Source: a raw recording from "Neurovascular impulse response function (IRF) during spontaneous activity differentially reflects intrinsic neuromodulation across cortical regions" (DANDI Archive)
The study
The authors use widefield imaging of dorsal cortex in awake, head-fixed mice to ask whether the coupling between spontaneous neuronal activity and haemodynamics depends on neuromodulation. Pupil, whisking and body movement track arousal.

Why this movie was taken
It is one of many recordings, a baseline before injection of noradrenergic receptor blockers, for comparison with recordings after injection. The mouse is a female Thy1-jRGECO1a with a cannula and a window over one hemisphere (anterior up; possibly rotated or mirrored). Metadata also list GRAB_NE, but no norepinephrine signal is shown. Left: population neuronal calcium (jRGECO1a). Right: total haemoglobin (blood volume) from reflectance. Both show change from each pixel's clip median, brighter being more (calcium -4.5 to +6.7% dF/F; haemoglobin -2.5 to +2.5 uM). The clip covers 54 s of a 10 Hz recording in 181 frames, about 0.3 s apart; every second haemoglobin frame is interpolated. No stimulus is given. Pupil is 17-25% of eye diameter, smallest at 44-46 s; whisking is highest at 48-50 s. Single cells are not resolved; images are smoothed, no motion or bleaching was corrected for this clip, and vessel artefacts can remain. Spatial scale is not recorded; the clip may be uneventful.

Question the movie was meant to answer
How do calcium and total haemoglobin vary across the exposed cortex during spontaneous activity, and are their changes related in place or time?

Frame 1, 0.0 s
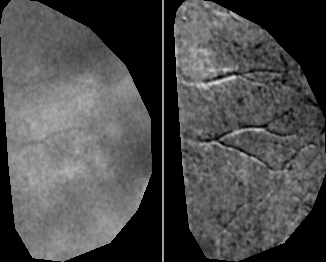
The system is one hemisphere of dorsal cortex in an awake mouse, where excitatory neurons share tissue with the pial vessels and capillaries that feed them. jRGECO1a, driven by Thy1 mainly in pyramidal cells, reports summed calcium from somata, dendrites and axons as populations fire. In other work, active neurons, interneurons and astrocytes relax arteriolar smooth muscle, so blood volume, read as total haemoglobin, rises about one to two seconds later (blood flow in awake mice lagged spontaneous firing by about 2 s in [PMC9235295]). Noradrenaline from the locus coeruleus, which tracks arousal, can both alter neuronal excitability and constrict vessels, so it could change this coupling. This baseline, before receptor blockade, asks how closely the two signals follow each other unprompted.

At the start, the cortex is in a mild, uneven state. Calcium is modestly raised in a broad mid-hemisphere band and patches behind it, and lower in anterolateral cortex and at the lateral edge, so regional populations are not equally active. Haemoglobin does not copy that map: it is below its median over most of the hemisphere, by about 1 uM anterolaterally and laterally, and near its median only in anteromedial cortex (taking the straight edge as the midline). One frame cannot reveal a lag, so this mismatch may reflect earlier activity. The paired bright and dark vessel edges suggest slight brain displacement, not local blood-volume change.

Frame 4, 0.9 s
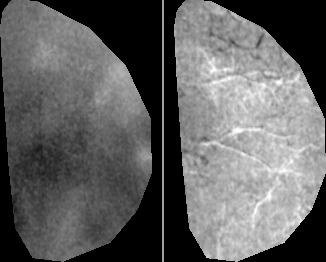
Neuronal activity and blood volume move in opposite directions here. The mid-hemisphere populations fall quiet: their calcium drops by 0.3 s and is well below its median by 0.9 s, lowest in medial cortex behind the middle. Other populations fire briefly in turn, with calcium rising posteriorly at 0.3 s and in an anterolateral patch and along the lateral edge at 0.6 s, then mostly fading. Sub-second, patchy shifts like these suit spontaneous network activity.

Haemoglobin meanwhile rises by about 1.4 uM across the hemisphere by 0.6 s and stays up, most in central and lateral cortex. Branching pial vessels now stand out as mostly single bright lines, probably dilated arterioles filling, although slight brain movement may contribute. The rise could be a delayed response to the earlier active band, but activity before the clip is unseen. Added haemoglobin can absorb fluorescence, but calcium was corrected for this and falls most medially, where blood volume rose less than in central and lateral cortex, so absorption is an unlikely cause.

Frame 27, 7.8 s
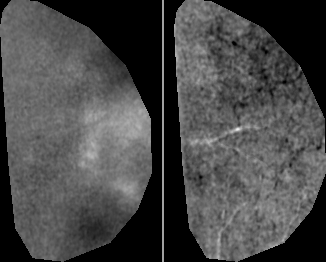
The cortex passes from a widespread activation into repeated lateral firing between spells of quiet, while blood volume swings more uniformly. Mid-hemisphere populations rebound from 1.2 s and peak at 2.1 s, probably through recurrent and thalamocortical drive, and a lateral group fires at 3.0 s. Lateral-edge populations fire at 4.2 s, fall silent with the rest of the cortex at 4.5 s, then resume more anteriorly at 5.1–5.4 s around a quiet centre, whose silence deepens at 6.0 s. By 7.8 s a patchy lateral group fires as anterolateral and posterior-lateral cortex quietens.

The 2.1 s activation is not followed by an overall haemoglobin rise: haemoglobin, raised since 0.6 s, is back near its median by 3.0 s and well below it at 4.8 s. It only stays slightly higher over the medial-central territory that fired than at the lateral edge. It rises across the hemisphere at 6.6 s, strongly on the anterolateral and lateral side, then falls by 7.8 s, lowest anterolaterally. A lagged response to lateral firing could contribute, but the rise also covers quiet cortex, so a shared vascular or systemic fluctuation, or an uncorrected signal change, is possible.

The large transverse vessels reverse contrast between 4.2 and 6.6 s, which suggests displacement, whereas thinner posterior branches brighten and fade with the tissue, as filling vessels should.

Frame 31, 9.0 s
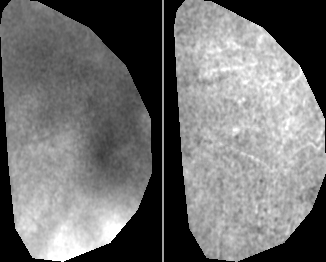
Activity passes from lateral to posterior cortex while blood volume climbs broadly. The lateral populations keep firing along the edge at 8.1 s, then drop below their median by 8.4 s as calcium rises in central and medial cortex. Posterior populations switch on at 8.7 s, most strongly posterior-laterally, and by 9.0 s posterior cortex is strongly active in two bright patches. If anterior is up, these are probably visual areas, recruited by internal thalamocortical or corticocortical drive since no stimulus is given.

Haemoglobin stays low until 8.4 s, then rises abruptly by about 1.5 uM by 9.0 s, ending highest in anterolateral and lateral cortex, now quiet. Its lateral part fits a response about 1 s after the lateral firing, but the rise also covers the rest of the hemisphere, so a shared vascular fluctuation probably adds to it. Posterior cortex shows no matching local peak yet; one delayed by about a second would be due around 9.6–10 s.

Between 8.4 and 9.0 s the same large vessels are outlined in both signals, as brain displacement would produce.

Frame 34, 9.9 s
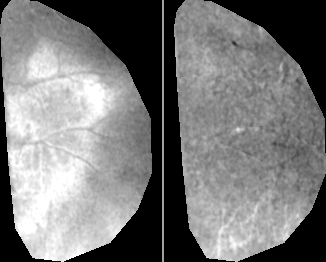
Cortical activity spreads from posterior areas into a large, synchronous medial and central burst. Posterior calcium fades only partly from 9.3 s, while anterolateral, frontal and lateral populations become active by 9.6 s around a quiet centre. Within the next 0.3 s, calcium surges from the frontal patch to posteromedial cortex, strongest medially and in a patch at the lateral side of the former quiet zone, and posterior populations fire again with it. So fast a spread probably reflects shared thalamocortical and long-range corticocortical drive; lateral cortex takes little part.

Haemoglobin falls across anterior and lateral cortex but rises posteriorly by 9.6 s, in branching vessels and tissue around them. This is about 0.9 s after posterior firing began and fits local neurovascular coupling. Any response to the new burst should come later.

Calcium change is smaller over vessels, which look brighter than quiet tissue and darker than active tissue. Vessel masking, not only displacement, therefore explains some lines in this signal.

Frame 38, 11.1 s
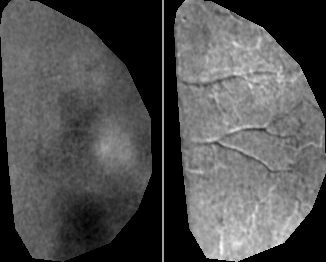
The medial burst decays over about a second, and activity passes to smaller posterior-lateral and lateral groups before most of the cortex falls quiet. Hemisphere calcium nearly halves by 10.2 s, when posterior populations are still the most active, brightest at the posterior-lateral edge. An oblique lateral group follows at 10.8 s, with anterolateral activity, and only the lateral group remains clearly active at 11.1 s. Posterior cortex, active from 8.7 to 10.2 s, is now lowest, probably because local inhibition and loss of shared excitatory drive silence it.

Haemoglobin outside posterior cortex dips at 10.2 s, then rises modestly by 10.8 s in an anterior-central patch that took part in the burst. This timing fits a response about 0.9 s after it, but medial cortex, where the burst was strongest, does not stand out. Posterior blood volume stays highest, about 1 uM above its median at 10.8 s, after sustained firing there. It remains high as the neurons fall quiet, as expected if vessels outlast the firing; the dark calcium patch is more local than this rise, so absorption alone is unlikely. Paired bright and dark edges along large vessels again suggest displacement.

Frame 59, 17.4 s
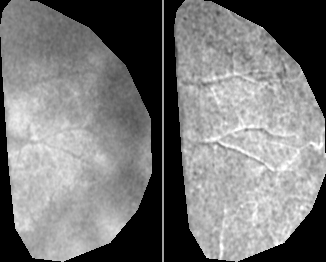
The cortex now gives a clear sign of local neurovascular coupling. An intense burst sweeps anterior-central and anterolateral cortex at 11.7 s, with calcium up to about 6%, while posterior-lateral neurons are silent; by 12.0 s an anterior-central band is still active, with a sharp lateral border. Haemoglobin is then below its median everywhere. By 12.6 s, 0.9 s after the burst, it is raised only in anterior-central cortex while posterior cortex stays low, and by 13.2 s it peaks in that band as the neurons fall quiet. A lag of about 0.9–1.5 s fits activity-driven arteriolar dilation, helped by smaller anterolateral firing at 12.9 s. Calcium is lowest within this blood-rich area, so residual absorption may deepen the apparent silence.

Posterior and lateral-edge neurons are active at 13.2 s and anterolateral ones at 13.5 s, and haemoglobin is broadly raised at 14.4 s, including in branching vessels. Yet lateral and anterolateral firing at 15.3 s is followed by low haemoglobin at 15.6–16.2 s, so a hemisphere-wide vascular fluctuation probably masks or outweighs that response.

By 17.4 s medial, posteromedial and posterior populations are strongly active, probably through shared long-range drive. Haemoglobin has already recovered broadly, with no medial peak; any response to this activity may still be to come.

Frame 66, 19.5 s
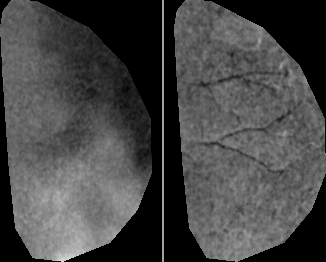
Neuronal activity alternates between the central and lateral networks before settling posteriorly, while blood volume drains from the whole hemisphere. The medial burst fades by 17.7 s as anterolateral-edge populations fire. Central cortex is quiet at 18.0 s, then a curved band from medial to mid-lateral cortex fires at 18.3–18.6 s, ending with an intense lateral focus. Anterolateral neurons follow at 18.9 s but are deeply quiet by 19.5 s, leaving posterior cortex most active. This alternation probably reflects connected regions being recruited in turn, then released into local inhibition or loss of excitatory drive.

Haemoglobin falls first anterolaterally, then more uniformly. The 17.4 s burst produces no overall rise, but it leaves its shape in the fall: at 18.0 s the medial and posterior territories that fired stay about 0.5 uM above median while anterolateral cortex is already well below it. Local dilation therefore probably slows a shared drain rather than failing. A response to the later bursts may still be due. Thin pial branches lose their brightness as tissue haemoglobin drops, which suggests a real loss of vascular volume, while displacement probably shapes the large vessel lines. Low haemoglobin cannot explain the calcium drop by absorption.

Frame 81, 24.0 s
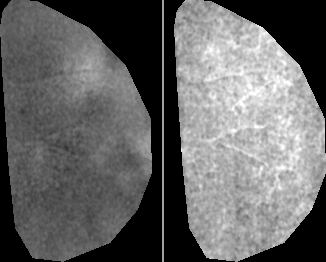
The anterior-central populations show coupling in the negative direction: where neurons fall quiet, blood volume drops most. Anterolateral calcium is low at 19.5 s; the anterolateral edge then fires intensely at 19.8 s, but anterior-central cortex beside it grows quieter, and by 20.4 s the silence covers both. Haemoglobin falls across the hemisphere, deepest over much of this territory, and the trough lingers there at 21.0 s as lateral blood volume recovers. Reduced vasodilator drive may deepen a shared vascular fall. No overall rise follows the 18.6–18.9 s bursts.

Activity then moves from a central-to-lateral band (21.0 s) to posteromedial cortex (21.6 s), the anterolateral edge (22.2–22.5 s), an intense lateral focus (23.1 s) and a broad central burst (23.4 s). The posteromedial group is followed at 22.2 s by a broad rise that spares frontal cortex rather than a matching local peak. By 24.0 s most neurons are quieter, while blood volume is high everywhere, especially in anterior-central and central cortex, probably combining responses to recent bursts with a global rise.

The large vessels turn dark at 23.4 s without a comparable tissue loss, then bright again, so displacement shapes them here.

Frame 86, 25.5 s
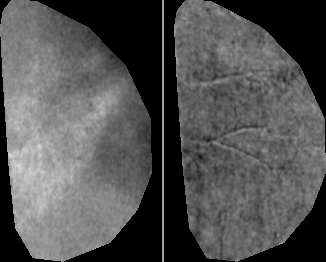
The neurons rebound while blood volume drains, so the hemisphere-wide signals run in opposite directions. Lateral-edge populations fire at 24.3 s and a wider lateral group at 24.6 s, then much of the cortex quietens. An intense anterolateral burst follows at 25.2 s. By 25.5 s that territory is quieter and activity has moved to medial and posteromedial cortex and an oblique band ending sharply at silent lateral cortex. This sequence probably reflects recruitment through long-range connections.

Haemoglobin falls from its 24.0 s peak across the hemisphere and is below median by 25.2 s, including over the bursting neurons. A drop spanning active and quiet regions suggests a shared vascular fluctuation. It is uneven, though: lateral cortex stays highest at 24.6 s and is still near its median at 25.2 s, about 0.9 s after it fired, when medial and frontal cortex are 0.4–0.9 uM below. That is moderate evidence for a local response beneath the shared fall. Falling absorption cannot explain the burst, which fades while haemoglobin stays low. Anterolateral and medial responses would be due after about 26 s.

At 25.2 s vessels look dark over active tissue but bright over quiet tissue, supporting vessel masking.

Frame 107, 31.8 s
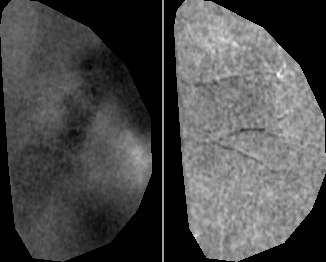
The anterolateral network now receives local vascular responses to two bursts, on top of hemisphere-wide swings. After the 25.2 s burst, haemoglobin at 25.8 s is about 1 uM below median across central and posterior cortex but only 0.2–0.5 uM below it frontally and anterolaterally, and by 26.4 s it is above median there while medial cortex is still low. Meanwhile a lateral group fires at 26.4 s and a medial-central burst follows at 26.7 s, after which haemoglobin at 27.6 s is slightly higher medially than anterolaterally.

Anterior-central and posterior-lateral groups fire at 28.8 s and the lateral edge at 29.7 s, before an intense anterolateral burst with a frontal patch at 30.6 s. By 31.8 s those neurons are deeply quiet and only the lateral edge stands out. Haemoglobin is lowest over anterior cortex during the burst; at 31.2 s it is near median anterolaterally while central cortex is lower, and by 31.8 s it is highest anteriorly, as delayed dilation would predict, although the rise covers the hemisphere.

Anterolateral haemoglobin also swings from low at 27.6–28.2 s to raised at 28.8 s after little visible firing, so this territory may respond strongly to shared fluctuation as well. The posterior-lateral burst leaves no matching peak at 29.4–30.0 s, when paired vessel edges suggest displacement.

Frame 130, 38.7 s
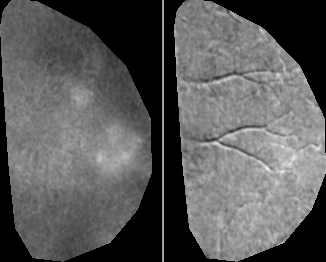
The anterior network now gives strong evidence for local coupling, because blood volume rises in one region while it is low in another. Anterior-central and anterolateral populations begin firing at 33.0 s, when haemoglobin is fairly even and slightly low, and burst intensely at 33.3 and 33.9 s (calcium up to about 6%) while central and posterior neurons are quiet. Haemoglobin starts to rise anterolaterally at 33.6 s and by 34.2 s is about 1.2 uM above median there but below it posteriorly. The lag of about 0.9 s fits delayed dilation, and a purely hemisphere-wide fluctuation cannot explain the pattern.

Anterior-central neurons are quiet by 34.2 s as the lateral edge fires, and haemoglobin stays high along anterolateral and lateral cortex at 34.8 s. At 35.4 s it is lowest in anterolateral cortex, overlapping the recent quiet zone, while a broad medial-central burst begins. Lost vasodilator drive probably contributes, supporting my 24.0 s reading.

Deep anterior-central silence from 36.3 to 36.9 s accompanies a hemisphere-wide haemoglobin trough at 37.2 s, deepest anterolaterally and in anterior-central cortex. Milder lateral and central activity returns by 38.7 s and haemoglobin recovers; reversing paired vessel edges at 37.2–38.7 s indicate displacement, not dilation then constriction.

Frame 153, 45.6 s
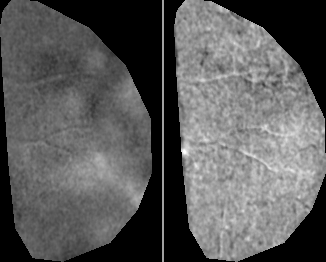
The lateral network now shows local coupling after each of its two strong bursts. An anterior-central to anterolateral group fires at 39.3 s, and at 39.9 s the lateral edge fires intensely with mid-lateral neurons. By 40.8 s, 0.9 s later, haemoglobin is about 0.8 uM above median in anterolateral and lateral cortex and near median posteriorly; anterior-central neurons are by then falling silent, probably through local inhibition or lost excitatory drive. A brief but strong medial-central burst at 41.4 s leaves only a slight medial haemoglobin rise at 42.0 s.

A second lateral-edge burst at 43.2 s coincides with low haemoglobin across most of the hemisphere. By 43.8 s blood volume is already above median along that edge while medial and anterior-central cortex stay low, and at 44.4 s it peaks there, so a uniform vascular fluctuation cannot explain the pattern. The 0.6–1.2 s lag fits delayed arteriolar dilation.

Posterior-lateral neurons burst at 45.0 s beside a deep anterior-central silence. By 45.6 s they form a weaker oblique band, and haemoglobin is broadly raised, most in the posterior-lateral cortex that fired and least in a small anterolateral zone. The pupil is smallest around now, so weaker noradrenergic constriction might contribute, but norepinephrine is not shown and one coincidence cannot test this.

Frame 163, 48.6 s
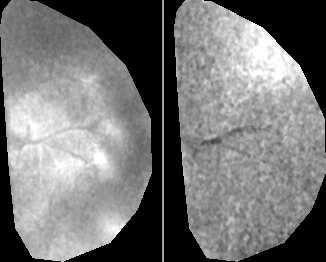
The anterolateral network gives the clearest local neurovascular response so far. An anterior-central band fires at 46.2 s, then activity narrows to an anterolateral focus that expands and intensifies by 47.1 s while central, lateral and posterior neurons fall quiet, probably through inhibition or lost excitatory drive. Haemoglobin shows no patch there at 46.8 s, is clearly raised in the same place at 47.4 s, reaches about 2.4 uM at 48.0 s and remains high at 48.6 s, although calcium has subsided by 47.7 s. Blood volume therefore peaks about 0.9–1.5 s after the firing and outlasts it, as delayed arteriolar dilation predicts. Haemoglobin elsewhere is near or below median until 48.0 s, so shared fluctuation cannot explain it.

At 48.6 s, medial-central and posterior populations fire broadly, with intense lateral foci, as whisking enters its most active period and the pupil begins to widen. Sensorimotor or arousal drive probably contributes; any haemoglobin response is not yet visible.

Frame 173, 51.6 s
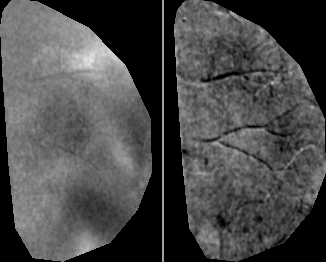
The medial-central network fires almost continuously for about 3 s, and blood volume follows only the first part. Calcium surges at 48.6 and 49.2 s, ebbs without returning to its median by 49.8 s, then climbs from 50.1 s to the strongest burst so far at 50.7 s, sparing lateral cortex. Recurrent and thalamocortical drive probably sustain it during heavy whisking, as the pupil widens.

Haemoglobin rises across the hemisphere at 49.2 s, and by 49.8 s it has become highest over medial-central and posterior cortex, with frontal cortex falling. This lag of about 0.6–1.2 s and the regional match fit delayed dilation on top of a shared rise. It then declines at 50.4 s, most anteriorly, and is below median over most of the hemisphere by 51.0 s, although the neurons are still firing strongly. Medial-central cortex loses least at first, but no medial peak follows the larger burst. Arousal-linked noradrenergic constriction might contribute, but this is untested.

Calcium collapses only by 51.6 s, leaving central neurons quiet and an anterolateral focus and oblique lateral strip active. Falling absorption cannot explain that collapse. Main vessels turn dark while a lateral branch stays bright, so displacement probably contributes alongside any constriction.

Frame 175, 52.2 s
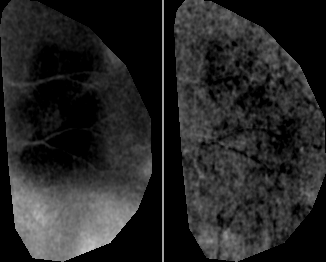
The cortex falls into its deepest and broadest silence of the clip so far, while posterior populations become modestly active. The quiet starts at 51.9 s in a central-to-mid-lateral band, as the anterolateral focus fades. By 52.2 s calcium has collapsed across frontal, anterior-central and central cortex, lateral neurons are less deeply quiet, and posterior populations fire behind a fairly sharp border. This spread probably reflects a shared down-state, from lost thalamocortical and recurrent excitation after the intense bursts; the opposite posterior change argues against a uniform signal loss.

Haemoglobin drains further, lowest in anterior-central to mid-lateral patches that partly overlap the silence. That fall began by 51.0 s, before the neurons went quiet, so the silence did not start it, and less absorption would raise fluorescence. Any vascular response to the silence or posterior firing should come after about 53 s.

Pial branches look bright in calcium over silent tissue, again fitting vessel masking. The large dark haemoglobin lines seen at 51.6 s fade, so displacement shaped them, but thin branches keep losing volume with the tissue, which leaves some real vascular emptying likely.

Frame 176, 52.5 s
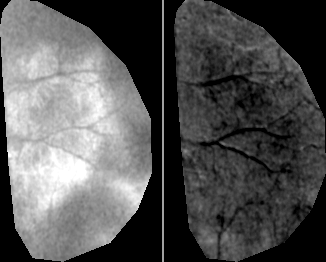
The silenced networks rebound together: within 0.3 s, anterior-central, central and medial populations go from deep quiet to strong firing, most intense in posteromedial cortex, with a weaker centre and lateral edge. Posterior neurons, active at 52.2 s, stay only modestly active behind a curved border, so they neither share the silence nor the full rebound, while an oblique posterior-lateral strip is active. Such a synchronous return suits a brief down-state ending through renewed thalamocortical and recurrent drive; large alternations like this are known from quiet wakefulness.

Tissue haemoglobin is still very low, so neither reduced absorption nor a vascular change explains so fast a rebound; blood volume is sampled too sparsely to show any change within this step. Any response to it should appear around 53.4 s or later, close to the clip's end.

The same pial branches flip from bright to dark in calcium as the tissue around them fires, strengthening vessel masking. In haemoglobin the large vessels darken without matching tissue loss, so displacement or residual artefact is likelier than constriction.

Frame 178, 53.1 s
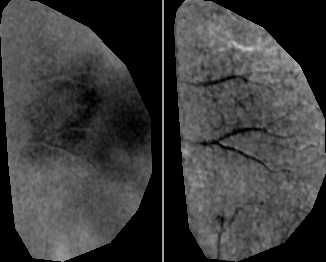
The rebound is over within about 0.3 s of its peak, and the central networks drop into a second down-state. Anterior-central, central and medial calcium is back near its median by 52.8 s, with weak remnants posteromedially, in the posterior-lateral strip and in a small mid-lateral patch. By 53.1 s the central, mid-lateral and lateral-edge populations are deeply quiet, while frontal and posterior cortex stay closer to median. Synchronous firing probably ended as recurrent excitation gave way to inhibition and lost thalamocortical drive.

Tissue haemoglobin is still more than 1 uM low over most of the hemisphere at 52.8 s, lowest centrally and at the posterior-lateral margin, so absorption cannot explain the collapse. It has barely recovered since 52.2 s, and only frontal and anterolateral cortex have risen clearly, with no peak posteromedially where firing was strongest. The 53.1 s map is interpolated between blood-volume samples, so its apparent early rise cannot be timed against the burst.

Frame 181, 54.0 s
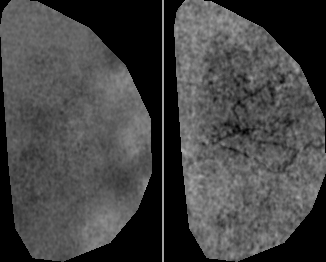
The central networks end the clip with one more swing from silence to firing, and blood volume ends lowest where they had been quiet. At 53.4 s anterior-central silence continues beside a mildly active anterolateral edge. By 53.7 s frontal, medial and central populations rebound modestly, probably through recurrent and thalamocortical drive, while the lateral edge stays quiet. By 54.0 s they subside as modest lateral-edge and posterior-lateral groups become active.

Haemoglobin recovers by about 1 uM to near its median at 53.4 s, 0.9 s after the 52.5 s burst, as delayed dilation would predict in time. Its map does not match the burst, however: it is highest anterolaterally and lowest centrally, so a shared fluctuation probably dominates. It then falls over anterior and lateral cortex, ending lowest in anterior-central to central cortex, 0.6–0.9 s after the silence there, and stays higher medially and posteriorly. Lost vasodilator drive probably contributes, as I suggested at 24.0 and 38.7 s. The response to the last rebound would come after the clip.

Overall, this baseline shows two things at once. Relative to the rest of the hemisphere, most regions gain blood volume about 0.9 s after they fire, but this local response rides on larger hemisphere-wide swings that do not follow calcium in that way. It cannot by itself test noradrenaline's role.

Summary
In this awake cortex, pyramidal populations (jRGECO1a) fire in regional bursts, and the vessels that supply them probably respond about 1 s later, on top of larger hemisphere-wide swings in blood volume. Activity moved between lateral, posterior, medial-central and anterolateral networks, often in under a second: posterior firing at 9.0 s was joined by a medial-central burst at 9.9 s, then a lateral group fired beside a silent posterior cortex at 11.1 s. Haemoglobin followed locally in many cases: posteriorly at 9.6–11.1 s, in anterior-central cortex at 12.6–13.2 s after an 11.7 s burst, anterolaterally at 34.2 s and 47.4–48.6 s, and along the lateral edge at 43.8–44.4 s. Elsewhere the shared swing hid the response, as at 24.0–25.5 s, when neurons burst while blood volume fell. Medial-central cortex then fired almost continuously from 48.3 to 51.3 s during heavy whisking, while haemoglobin rose and then drained; from 51.9 s central networks alternated between deep silence and synchronous rebound. Shared thalamocortical and recurrent drive probably produced these swings, but neither was measured.

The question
Calcium and total haemoglobin both vary across the cortex and are related in place and time, once the shared part is separated. About 80% of the smoothed haemoglobin variation is common to the hemisphere, against 57% for calcium. After subtracting that common part, a region's haemoglobin follows its own calcium with a best lag of about 0.9 s (mean correlation 0.49; time-shifted data stay within about 0.11), positively in every region, in each third of the clip and without the large 46–50 s events. Of 37 moments of strong regional contrast in calcium, 29 were followed 0.9–1.2 s later by a similar haemoglobin map (spatial correlation above 0.3), against about 27% for random pairings. Even the 17.4 s medial burst, which produced no overall rise, left relatively more blood in the territory that had fired; the 50.7 s burst left little. The hemisphere means behave differently: haemoglobin tends to be high about 0.6 s before calcium is high and low about 2 s after. Haemoglobin is sampled only every 0.6 s, so lags are coarse; displacement complicates the large vessel lines, and noradrenaline's role cannot be judged from this baseline.

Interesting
1. The shared blood-volume swing does not follow mean calcium as the local response does: it leads by about 0.6 s (correlation 0.53) and opposes it about 2 s later (-0.39; chance limit about 0.32), as when blood drained during continued firing at 50.4–51.3 s while the pupil widened. Another baseline of this mouse shows the same order, but one of another mouse shows haemoglobin following calcium, so it is not general. Arousal-linked noradrenergic constriction, vasomotion or blood pressure could drive it. The order is fairly clear here; the cause is a guess. Aligning the shared swing to GRAB_NE, pupil and blood pressure would separate these.

2. Central networks went from deep silence to strong firing within 0.3 s (52.2–52.5 s), while posterior cortex stayed modestly active throughout behind a fairly sharp border. This suggests down-states confined to connected regions. The swing is clear; the mechanism is a guess. Laminar recordings on both sides of the border, with thalamic silencing, would test it.

3. The local lag may depend on noradrenergic state. Four baseline clips from three mice all show a positive regional relation at about 0.9–1.2 s, though weaker in one, whereas two clips under receptor blockade (two mice) peak later, at about 2.4–3 s. Confidence is low: one minute per recording, and the pupils are much smaller after blockade, so lower arousal or sleep could explain it. Fitting response functions to whole recordings, matched for pupil size and with vehicle injections, would test it.

